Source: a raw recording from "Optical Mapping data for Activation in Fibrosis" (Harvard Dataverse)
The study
Voltage-dye mapping of paced atria from 7 animals, 3 control and 4 with a history of persistent atrial fibrillation (AF), each paced from four sites, to compare electrical activation.

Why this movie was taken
It is one recording of that collection, not chosen for its content. It shows the epicardial left atrial roof of an isolated, perfused goat heart after at least 6 months of induced AF; any arrhythmia was shocked away before pacing. Dye di-4-ANEPPS; blebbistatin suppresses contraction. Pacing is from the 'bottom' (AV-groove side) electrode, possibly not the screen bottom: S1 every 500-600 ms, then one premature S2. Left: raw fluorescence. Right: same field, -dF/F against the first 40 ms, brighter = depolarised, fixed black -0.3% to white 2.6%, smoothed. Field 17 x 17 mm, 85 µm per movie pixel; 500 frames, 1.98 ms each (6 camera frames averaged), covering 3.948-4.938 s of 8 s. Authors' windows from movie start: S1 42-132 ms (3.990-4.080 s), S2 272-502 ms (4.220-4.450 s); listed coupling 240 ms, unverified. Stimulus instants are not given. Dim areas are noisy; drift and motion are uncorrected.

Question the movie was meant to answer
When, where and how does the voltage signal change across the field around the regular and premature beats?

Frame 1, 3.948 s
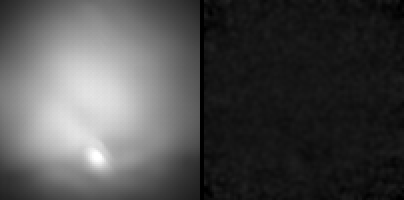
The atrial wall here is a thin sheet of myocytes joined end to end, and less densely side to side, by gap junctions. When a paced cell reaches threshold, its sodium channels open, and the current passing into its neighbours brings them to threshold too, so a wave of depolarisation crosses the roof. Calcium current then sustains the action potential until potassium currents repolarise the cells and sodium channels recover. In other work, months of AF shorten atrial action potentials and refractoriness, and fibrosis between bundles can slow or divert conduction. The premature S2 tests this by asking cells to conduct before recovery may be complete. Di-4-ANEPPS in the membranes reports voltage from many cells per pixel, including some below the epicardial surface, while blebbistatin largely uncouples this from contraction.

The roof is now probably in diastole, with myocytes near resting potential between paced beats: the voltage map is uniformly near zero, with only faint noise and no wavefront. Because these first 40 ms define zero, the map shows no difference across the tissue but cannot give absolute resting voltage. The uneven raw fluorescence, including the intense spot, reflects dye, illumination and tissue optics rather than local excitation.

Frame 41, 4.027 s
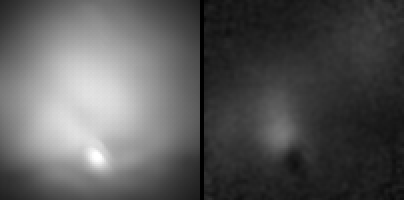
The regular S1 beat is now exciting the roof, with timing that fits the authors' S1 window. Myocytes stay near baseline until about 4.00 s, when a patch beside the intense spot begins to depolarise; it is clear at 4.013 s and near its full signal by 4.027 s, as sodium current presumably recruits coupled neighbours. From there a weak signal spreads outward in order: tissue midway across the field leaves baseline at about 4.010-4.015 s, and a second region about 10 mm away, toward the opposite corner, at about 4.02 s. By 4.027 s the tissue between is almost as depolarised as that second region, and faint depolarisation also reaches the near side of the field. One connected wave is therefore the simplest reading, although breakthrough from deeper fibres or light scattered within the wall could contribute.

The patch climbs over some 20-25 ms, much longer than a single myocyte's upstroke, probably because each pixel pools cells and depths activated at different times; slow conduction through fibrotic tissue could add to this. The negative spot beside it sits on the intense raw spot and was already present before the beat, so it probably reflects slight motion rather than hyperpolarisation.

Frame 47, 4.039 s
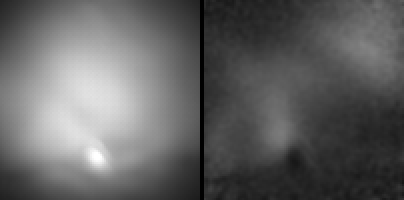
The S1 beat is still recruiting the roof, and the strongest depolarisation is passing to the second region. Its myocytes, weakly depolarised at 4.027 s, climb steadily until they match or slightly exceed the first patch by 4.039 s, forming an oblique patch of strong signal about 4-5 mm across. Meanwhile the first patch has stopped rising and holds a plateau, as expected once calcium current balances the early potassium currents, while weaker depolarisation spreads into tissue on the side toward the band and beyond. This lasting, growing signal makes the second region a real part of the beat.

The first patch led by roughly 20 ms over about 10 mm, near 0.5-0.6 m/s for one connected wave, which is plausible for atrial muscle. The graded rise of the tissue between favours such a wave, but added arrival from depth or from outside the field cannot be excluded. The region's oblique shape may follow fibre direction, though that is a guess.

Tissue beside the band, on the side toward the negative spot, remains near baseline, so it is either activating later or giving too little signal to tell.

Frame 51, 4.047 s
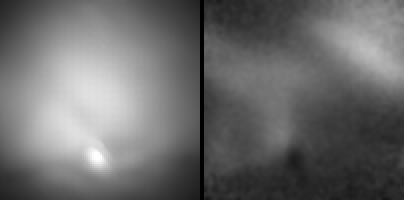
The S1 action potential is still building in the band, where myocytes keep depolarising steadily and now give by far the strongest signal on the roof. The band lengthens toward both ends, while its flank facing the first patch steepens almost without moving. This would fit faster conduction along a bundle than across it, since gap junctions are denser end to end, with lateral spread perhaps slowed by fibrosis. Fibre direction is not visible, however, and a local difference in signal strength could also make that edge.

Weaker depolarisation also builds in a broad sheet reaching the far side of the field, away from the band, so the beat is recruiting tissue in more than one direction. The first patch holds its plateau, and only looks weaker beside its brightening neighbours; its cells are probably still in the calcium-supported phase of the action potential. The tissue between the band and the negative spot has only a weak signal.

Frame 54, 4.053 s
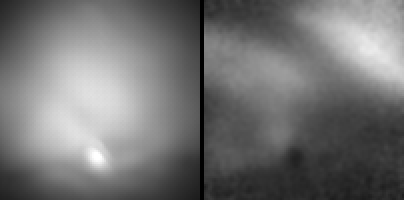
The S1 depolarisation is still deepening in both recruited regions, more by growing in place than by travelling. Myocytes in the band climb at every step to by far the strongest signal yet, and the band reaches farther along its length while its flank toward the first patch stays almost fixed. A free front at about 0.5-1 m/s would cover 3-6 mm in these 6 ms, so this growth probably reflects layers at different depths activating in succession within each pixel, or slow conduction across the band.

The broad sheet also strengthens, most clearly far from the first patch, and gains an oblique edge facing the band. Between them lies a strip of weaker depolarisation, fading toward baseline at one end. Its middle rises in step with both neighbours, so weak local signal is likely there; the cells at its faint end may activate late or be poorly coupled by fibrosis. Block is not shown. The first patch still holds its plateau, and the tissue beyond the negative spot gives only a weak, slowly rising signal.

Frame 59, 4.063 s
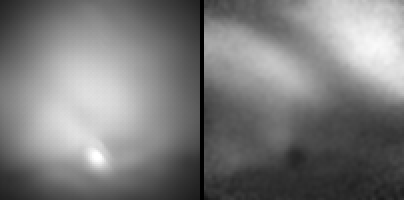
The S1 beat is now most active in the broad sheet, whose myocytes depolarise further at each step and organise into a second oblique band roughly parallel to the first. The rise is strongest along the edge facing the first band, beginning toward the middle of the field and strengthening back along that ridge. The shared orientation makes fibre-guided conduction more plausible, though neither fibres nor fibrosis are visible.

The first band gains little more and is close to its peak; most of its late growth is toward the nearby field corner, where tissue probably activates later or includes deeper layers still depolarising. Its flank toward the sheet moves little. The strip between them stays weaker, yet its middle depolarises at nearly the same time as both bands, which favours weak local signal, or light scattered from them, over late activation. Its outer end rises roughly 10 ms later, so delayed or poorly coupled cells remain possible there.

The original patch has only just begun to fade, about 50-60 ms after its upstroke, as early repolarisation would do. Tissue beyond the negative spot rises slowly to a weak signal, about a sixth of the first band's.

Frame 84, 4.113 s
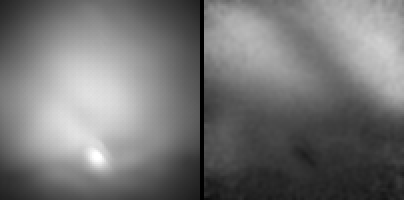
The S1 beat passes from late recruitment into repolarisation. Until about 4.08 s, myocytes at the far end of the second band are still depolarising, and its strongest signal shifts into that corner of the roof. Both bands then weaken almost in place, the first from about 4.07 s and the outer second band from about 4.09 s. This order roughly follows activation, as expected when calcium current wanes and potassium currents take over in each region. Both remain well above baseline at 4.113 s, so many cells are still partly depolarised and may not have recovered their sodium channels.

The outer end of the strip between the bands, near baseline earlier, gains signal until about 4.087 s. That supports late activation there, although optical spread from its neighbours could contribute. The strip stays weaker throughout, so poor coupling or low local signal remains possible.

The original patch, first to activate, is also furthest into repolarisation: it has fallen to about half its peak. The negative spot gives way to a streak on the other side of the intense raw spot, which favours tissue displacement over a voltage change.

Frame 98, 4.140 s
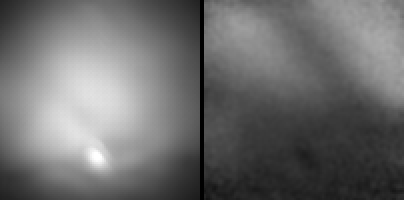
The S1 beat is repolarising gradually across the roof, with no new excitation. Myocytes in both bands lose signal at every step, falling by very roughly a fifth to a quarter in 27 ms. They fade almost in place, with the first band still the stronger, so repolarisation shows no sharp front sweeping the sheet. That fits potassium currents outweighing waning calcium current in each region, while pooled layers activated at different times blur the decline. Drift may contribute, but both bands keep a clear signal about 100 ms after recruitment, so some cells probably remain partly depolarised and refractory.

The strip between the bands fades with them. If it were weaker only because it activated late, it might be expected to hold its signal longer; its weakness through rise and decay therefore favours low local signal, though poor coupling remains possible. The streak at the intense spot now differs less from its surroundings while the tissue around it repolarises smoothly, consistent with a small displacement easing rather than a local voltage change.

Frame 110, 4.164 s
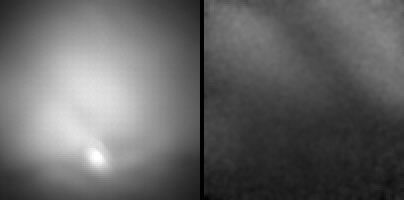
The S1 beat continues to repolarise as the roof moves into the later part of its action potential. Myocytes in both bands lose very roughly a third of their remaining signal in 24 ms. The first band falls somewhat faster than over the previous 27 ms, whereas much of the second band keeps nearly the same pace, so the larger fraction lost there mainly reflects how little signal remains. The faster fall in the first band fits calcium current shutting down while inward-rectifier potassium current, which other work finds increased in long-standing AF, pulls cells back toward rest. The bands fade together and in place, and the strip between them stays weaker, so repolarisation still shows no travelling front.

Cells in both bands remain visibly above baseline some 120 ms or more after recruitment, so many sodium channels are probably still unavailable. The authors' S2 window opens about 56 ms later, leaving limited time to recover.

The streak at the intense spot has now merged into its surroundings, as a small tissue displacement would when passing back through its starting position.

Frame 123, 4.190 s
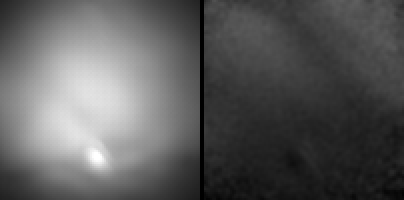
The S1 beat is now in late repolarisation, and the first band is giving up its lead. Its myocytes lose nearly half of their remaining signal in 26 ms, while those in the second band lose about two fifths, so the two end up almost equal. Most cells reach half-repolarisation roughly 105-120 ms after their upstroke, so recovery largely repeats the order of arrival: the inner second band and the first band recover first, and the outer second band, activated some 10-15 ms later, recovers about 10 ms later. That is expected if action potential durations are similar across the roof.

Both bands still fade in place and keep a weak signal, so the last cells, perhaps in later-activated layers, are probably still returning to rest while sodium channels recover elsewhere. No new wavefront appears, so S2 has not yet captured the visible roof.

A small negative spot with a faint brighter line beside it re-emerges at the intense raw spot, back on the side where it lay early in the beat. Its return while the neighbouring tissue repolarises smoothly favours continuing displacement over a voltage change.

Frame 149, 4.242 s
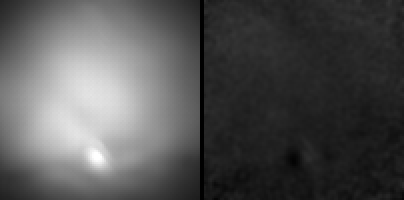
The S1 beat is finishing: myocytes in both bands return close to their diastolic baseline, and the roof becomes almost uniform. Most of the loss comes by about 4.224 s and then levels off, as expected when inward-rectifier potassium current brings cells near the potassium equilibrium potential and little driving force remains. The second band fades along with the first, leaving only a trace of signal at the far side. From recruitment to near-baseline takes roughly 160-200 ms, an approximate regional duration because each pixel pools cells and drift is uncorrected.

Most sodium channels are probably recovering, but a near-rest signal does not prove full excitability, since recovery can lag behind voltage.

No S2 wavefront is visible, although the authors' window opened at 4.220 s. If the listed 240 ms coupling holds, with similar conduction delay, the first patch should respond at about 4.24 s, so a slight further delay would not yet mean block. The negative spot and its brighter neighbour persist as the voltage signal fades, again favouring displacement.

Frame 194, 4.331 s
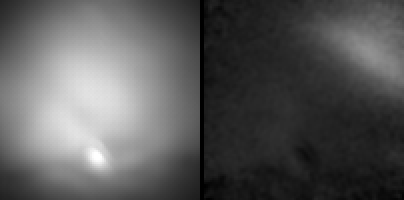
The premature S2 now re-enters the roof but spreads with a much longer delay than S1. Myocytes in the original patch, beside the intense spot, begin to depolarise at about 4.245 s, roughly 245 ms after their S1 response, which fits the listed coupling. Their signal peaks around 4.275 s at only about half its S1 size, reaches weakly toward the near side of the field, and fades by about 4.317 s. The first-band region stays quiet until about 4.305 s, is clear by 4.317 s and re-forms its oblique band by 4.331 s. The lag between these regions grows from roughly 20 ms to about 60 ms.

Incompletely recovered sodium channels probably supply less current to neighbours, so each takes longer to reach threshold; fibrosis could worsen this. If one wave crossed directly, it averaged near 0.2 m/s, but the patch's signal dies out within a few millimetres and the tissue between rises only weakly, from the band side first. A detour or deeper route is therefore at least as likely as slow direct conduction, although light scattered from the band could give that weak rise. The patch's small signal may mean that only some of its layers responded. The second-band region is still near baseline: late or blocked, not yet distinguishable.

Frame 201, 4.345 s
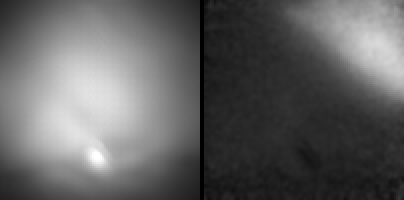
The S2 beat is now firmly established in the first-band region. Its myocytes depolarise at every step, and the signal fills in toward the nearby field corner and extends along the band to the field margin, where the outer end of the strip also starts to depolarise. The flank facing the original patch advances only about a millimetre or less in 14 ms and lies within about half a millimetre of its S1 position. That repetition supports a fixed feature, such as fibre direction, weak coupling or low local signal, rather than a boundary created by prematurity alone.

From first faint rise to strong signal, the band takes roughly 30 ms, broadly similar to S1. The extra S2 delay therefore probably accumulated mostly before the wave reached this region, in tissue still recovering its sodium channels or on a longer route.

The second-band region remains at baseline, although during S1 it was already depolarising while the first band built up. The premature beat has thus changed the recruitment pattern, but delay and block still cannot be separated.

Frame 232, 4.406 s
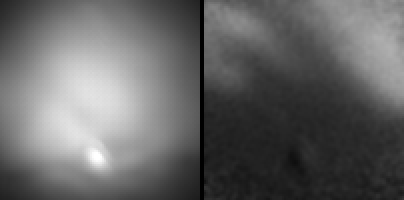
The S2 beat finally reaches the second-band region, so this tissue was late rather than permanently blocked. Its myocytes show only a trace of signal until about 4.38 s, rise at the far corner by 4.386-4.396 s, then depolarise as two lobes by 4.406 s: an oblique ridge pointing toward the middle of the roof and a patch along the nearby edge. They trail the first band by about 70 ms, against 0-20 ms in S1.

The order of recruitment has also reversed. S1 built this ridge from the middle toward the corner, whereas S2 enters from the corner. Across the strip, the main upstroke jumps from about 4.33 s on the first-band side to about 4.40 s on the other within roughly a millimetre. The direct route therefore probably failed, while tissue near or beyond the margin carried the wave around. A faint signal along the margin joining the bands, present from about 4.35 s, could be weak conduction on that route or light scattered from the first band. The ridge advances some 4-5 mm in 10 ms, roughly 0.4-0.5 m/s, so a detour explains the delay better than slow local conduction.

Meanwhile the first band peaks near 4.355 s and repolarises in place. Such dispersion can favour re-entry, but none is visible.

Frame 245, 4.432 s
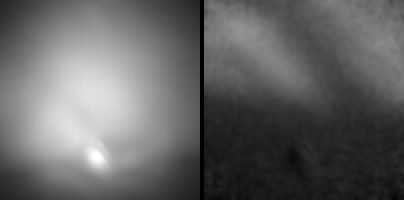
The S2 wave is still travelling along the second band, recruiting myocytes from the far corner toward the middle of the roof. The two lobes merge by about 4.420 s as the tissue between them depolarises. The ridge then lengthens, and its strongest signal shifts inward by 4.432 s. This continued advance confirms that S2 runs opposite to the S1 build-up along the same axis, which supports a fixed fibre or structural pathway.

The wave is slowing as it goes. Its leading end covers about 4-5 mm in these 26 ms, near 0.2 m/s on average, against the 0.4-0.5 m/s of its entry, and most of that advance comes in the first half. Weakening sodium current in incompletely recovered cells, poorer coupling, or a rising load as the ridge meets tissue already activated could each contribute.

The first band keeps repolarising in place and now roughly matches the ridge. The strip between stays weak, again favouring low local signal or poor coupling. Tissue around the original patch remains near baseline, so no re-excitation is visible.

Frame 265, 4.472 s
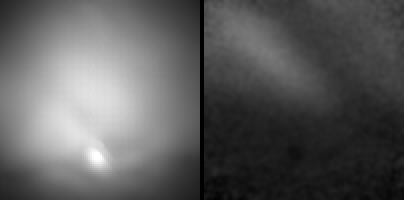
The S2 beat moves from recruitment into repolarisation, and its spread toward the middle of the roof ends. Myocytes in the inner part of the second band strengthen until about 4.44 s, but the tip gains at most about a millimetre. The patch along the nearby edge and the outer ridge begin to fade sooner, leaving a narrower ridge, so the start of the decline follows S2's order of arrival. At its peak the second band reaches only about 60% of its S1 signal, whereas the first band reached about 85%, so S2 may have recruited fewer of its layers or given smaller action potentials there.

The first band, excited much earlier, fades in place to about a quarter of its peak some 165 ms after onset. It had fallen to much the same fraction at this interval after S1, so its action potential shows no clear shortening despite the premature beat.

The wave may have stopped against incompletely recovered cells, at a structural boundary, or where signal becomes too weak to follow. The strip and the original patch's surroundings show no new rise, so there is still no visible re-entry.

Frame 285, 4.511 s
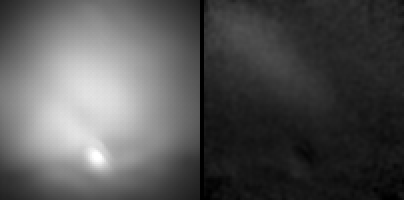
The S2 beat is now repolarising throughout the visible roof. Myocytes in the second band lose roughly half of their remaining signal in 39 ms, fading almost in place as potassium currents presumably pull them toward rest. Although S2 reached the inner end about 20 ms after the corner, both pass half-repolarisation within a few milliseconds of each other, at about 4.502-4.506 s. The later-activated inner cells therefore have the shorter action potentials, perhaps because current flowing into already recovering neighbours speeds their return, though pooled layers could blur the comparison.

The first band's residue sinks to about a tenth of its peak by 4.50 s, some 190 ms after onset. That is much the same course as after S1, so this band shows no clear shortening.

The first band is thus nearly at rest while the second remains partly depolarised, a difference that could permit re-excitation. No new rise crosses the strip, perhaps because too little current passes between them or sodium channels remain unrecovered. The negative spot and its brighter neighbour sharpen again, favouring displacement.

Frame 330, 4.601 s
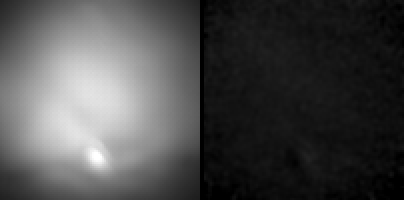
The S2 beat completes repolarisation, and the visible roof returns to an almost uniform, near-resting state. Myocytes in the second band lose most of their remaining signal by about 4.555 s, then level off to a trace by 4.571-4.587 s, as expected when potassium current brings them close to its equilibrium potential. They fade in place along the whole ridge. Tissue outside the bands darkens slightly too, so drift may exaggerate the fall.

The second band settles very roughly 55-70 ms after the first, a little less than the 70-90 ms by which S2's main upstroke reached it later. Its delayed recovery therefore mostly reflects late arrival. From half-rise to 80% recovery it takes about 130-155 ms, against some 160-175 ms after S1, so its action potential seems modestly shorter after S2, as expected of a premature beat; the first band, near 160 ms in both, changes little. Drift makes these durations approximate.

No new front appears as the second band recovers, so S2 ends here without visible re-entry. At the intense spot, the negative and brighter sides vanish and return swapped, strong evidence for tissue displacement, not voltage.

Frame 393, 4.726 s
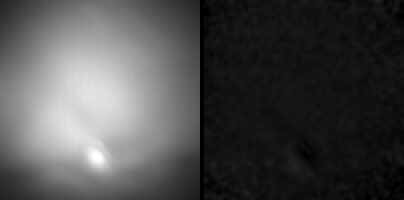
The roof stays electrically quiet after S2, and myocytes in both bands remain near resting potential for the whole 125 ms, with no new wavefront. By now about 340 ms have passed since S2 entered the second band and about 410 ms since it recruited the first. Most cells have therefore probably regained excitability, so the quiet more likely reflects the lack of an arriving wave than lasting refractoriness. A circulating S2 wave would probably have re-entered such tissue, so its continued absence strengthens the case that S2 ended without re-entry in view, though activity outside the field or in weakly reporting layers cannot be excluded.

At the intense spot, the negative and brighter sides weaken by about 4.68 s and then swap again by 4.706 s. Because this reversal occurs without local excitation, it supports displacement; residual ventricular motion or perfusion could be moving the tissue, but that is a guess.

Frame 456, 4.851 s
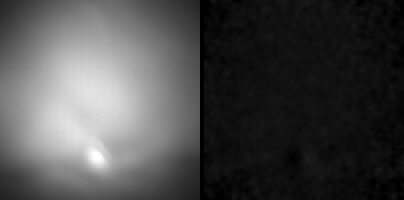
The roof remains at electrical rest, with myocytes in both bands near their diastolic baseline for another 125 ms and no wavefront arriving from any side. About 530 ms have now passed since S2 began to recruit the first band and 465 ms since it entered the second, so most sodium channels have probably recovered. The continued quiet further weakens the idea of a circulating S2 wave. It also shows that no sinus, ectopic or new paced beat has visibly reached the roof nearly 600 ms after S2 entered, about one S1 interval; a pause in pacing after S2 is likely, but stimulus times are not given.

At the intense spot, the paired signal vanishes by about 4.767 s, returns swapped by 4.809 s and is weakening again by 4.851 s. Reversals roughly 100 ms apart suggest the tissue is rocking with a period near 200 ms. Without atrial excitation, the cause is probably mechanical, such as perfusion or ventricular movement, though which is a guess.

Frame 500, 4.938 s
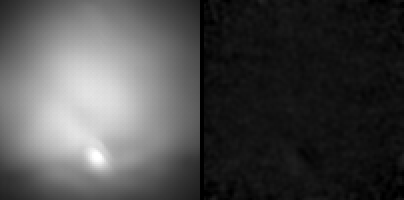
The roof stays at electrical rest to the end of the recording, with myocytes in both bands near their diastolic baseline for another 87 ms. About 680 ms have now passed since S2 first appeared near the original patch, longer than the 500-600 ms S1 interval, so regular pacing has probably paused. No spontaneous beat visibly replaces it, and no S2 wave returns to tissue that has very likely recovered excitability. In this one recording, therefore, the premature beat delayed and partly reversed recruitment without visibly starting an arrhythmia.

At the intense spot, the paired signal turns through an intermediate orientation at 4.880 s, is swapped by 4.894 s and weakens by 4.938 s. This fits the roughly 200 ms rhythm noted earlier, but the tissue probably swings along a curved path rather than simply back and forth. Brief darkening of the dim corner nearby comes and goes without a wavefront, so motion or low light explains it better than voltage.

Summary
Atrial myocytes pass excitation through gap junctions: sodium current starts each action potential, calcium current sustains it and potassium currents end it. The roof began near rest. S1 appeared in a patch beside the intense spot at about 4.00 s, spread weakly but in order across the field at roughly 0.5-0.6 m/s, and then built two roughly parallel oblique bands with a weaker strip between them. Recruitment continued until about 4.08-4.09 s. The bands then repolarised almost in place, nearing baseline by 4.224-4.242 s.

S2 appeared weakly in the original patch at about 4.245 s, but the first band responded only from about 4.308 s, and the second from about 4.386 s. This second band filled from the far corner inward, opposite to S1, and reached only about 60% of its S1 signal. Incomplete sodium-channel recovery, fibrosis-related weak coupling and a detour could each contribute; the movie does not separate them. Both bands returned close to rest by about 4.59 s, and no further wave appeared up to 4.938 s, so S2 caused no visible re-entry.

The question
The movie answers this partly. When and where are fairly clear: S1 recruits patch, first band and second band within tens of milliseconds (4.00-4.08 s), whereas S2 takes about 140 ms from patch to second band (4.245-4.386 s). Frames at 4.406-4.432 s show S2's reversed spread; 4.472 s shows the second band outlasting the first. How is less clear. S1 is linked by a faint graded wave, but S2 is not: its patch signal dies out within a few millimetres, and at the strip the main upstroke jumps about 70 ms within roughly a millimetre. Stimulus times are missing and pixels pool depths and scattered light, so slow direct conduction, deeper paths and routes outside the field remain possible. Motion disturbs the intense spot but is too small to explain the patch or bands. For comparison, a control heart (G19011) and another AF heart (G19013) with the same listed coupling kept nearly the same activation order in both beats. One recording cannot show that AF or fibrosis caused the pattern.

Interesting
First, S2 reversed the second band's recruitment. This could mean functional block on the usual route and entry by a detour. In human right atria, extrasystoles likewise increased conduction delay and block, and asynchrony between layers (PMC7074567). I am confident of the reversal, moderately of this explanation. Wider-field or endocardial mapping at stepped coupling intervals could find the route and the interval at which it switches.

Second, the weak strip and the first band's edge kept their place in both beats. They may mark a fibre boundary, fibrosis or poor coupling, but low dye signal is a strong alternative. My confidence in a structural cause is low to moderate. Registered histology for fibres, collagen and connexins, plus microelectrodes, could decide.

Third, the beats changed action potential duration unevenly. From half-rise to 80% recovery, the first band took about 160 ms in both beats, while the second shortened from about 160-175 to 130-155 ms. The stable first band might reflect the weakened rate adaptation described in persistent AF (PMC4795605); the second band's shortening might come from its late, partial recruitment beside recovering tissue. My confidence is low because drift and pooled depths affect the timing. Motion-corrected durations or microelectrode recordings across coupling intervals, in AF and control hearts, would test it.

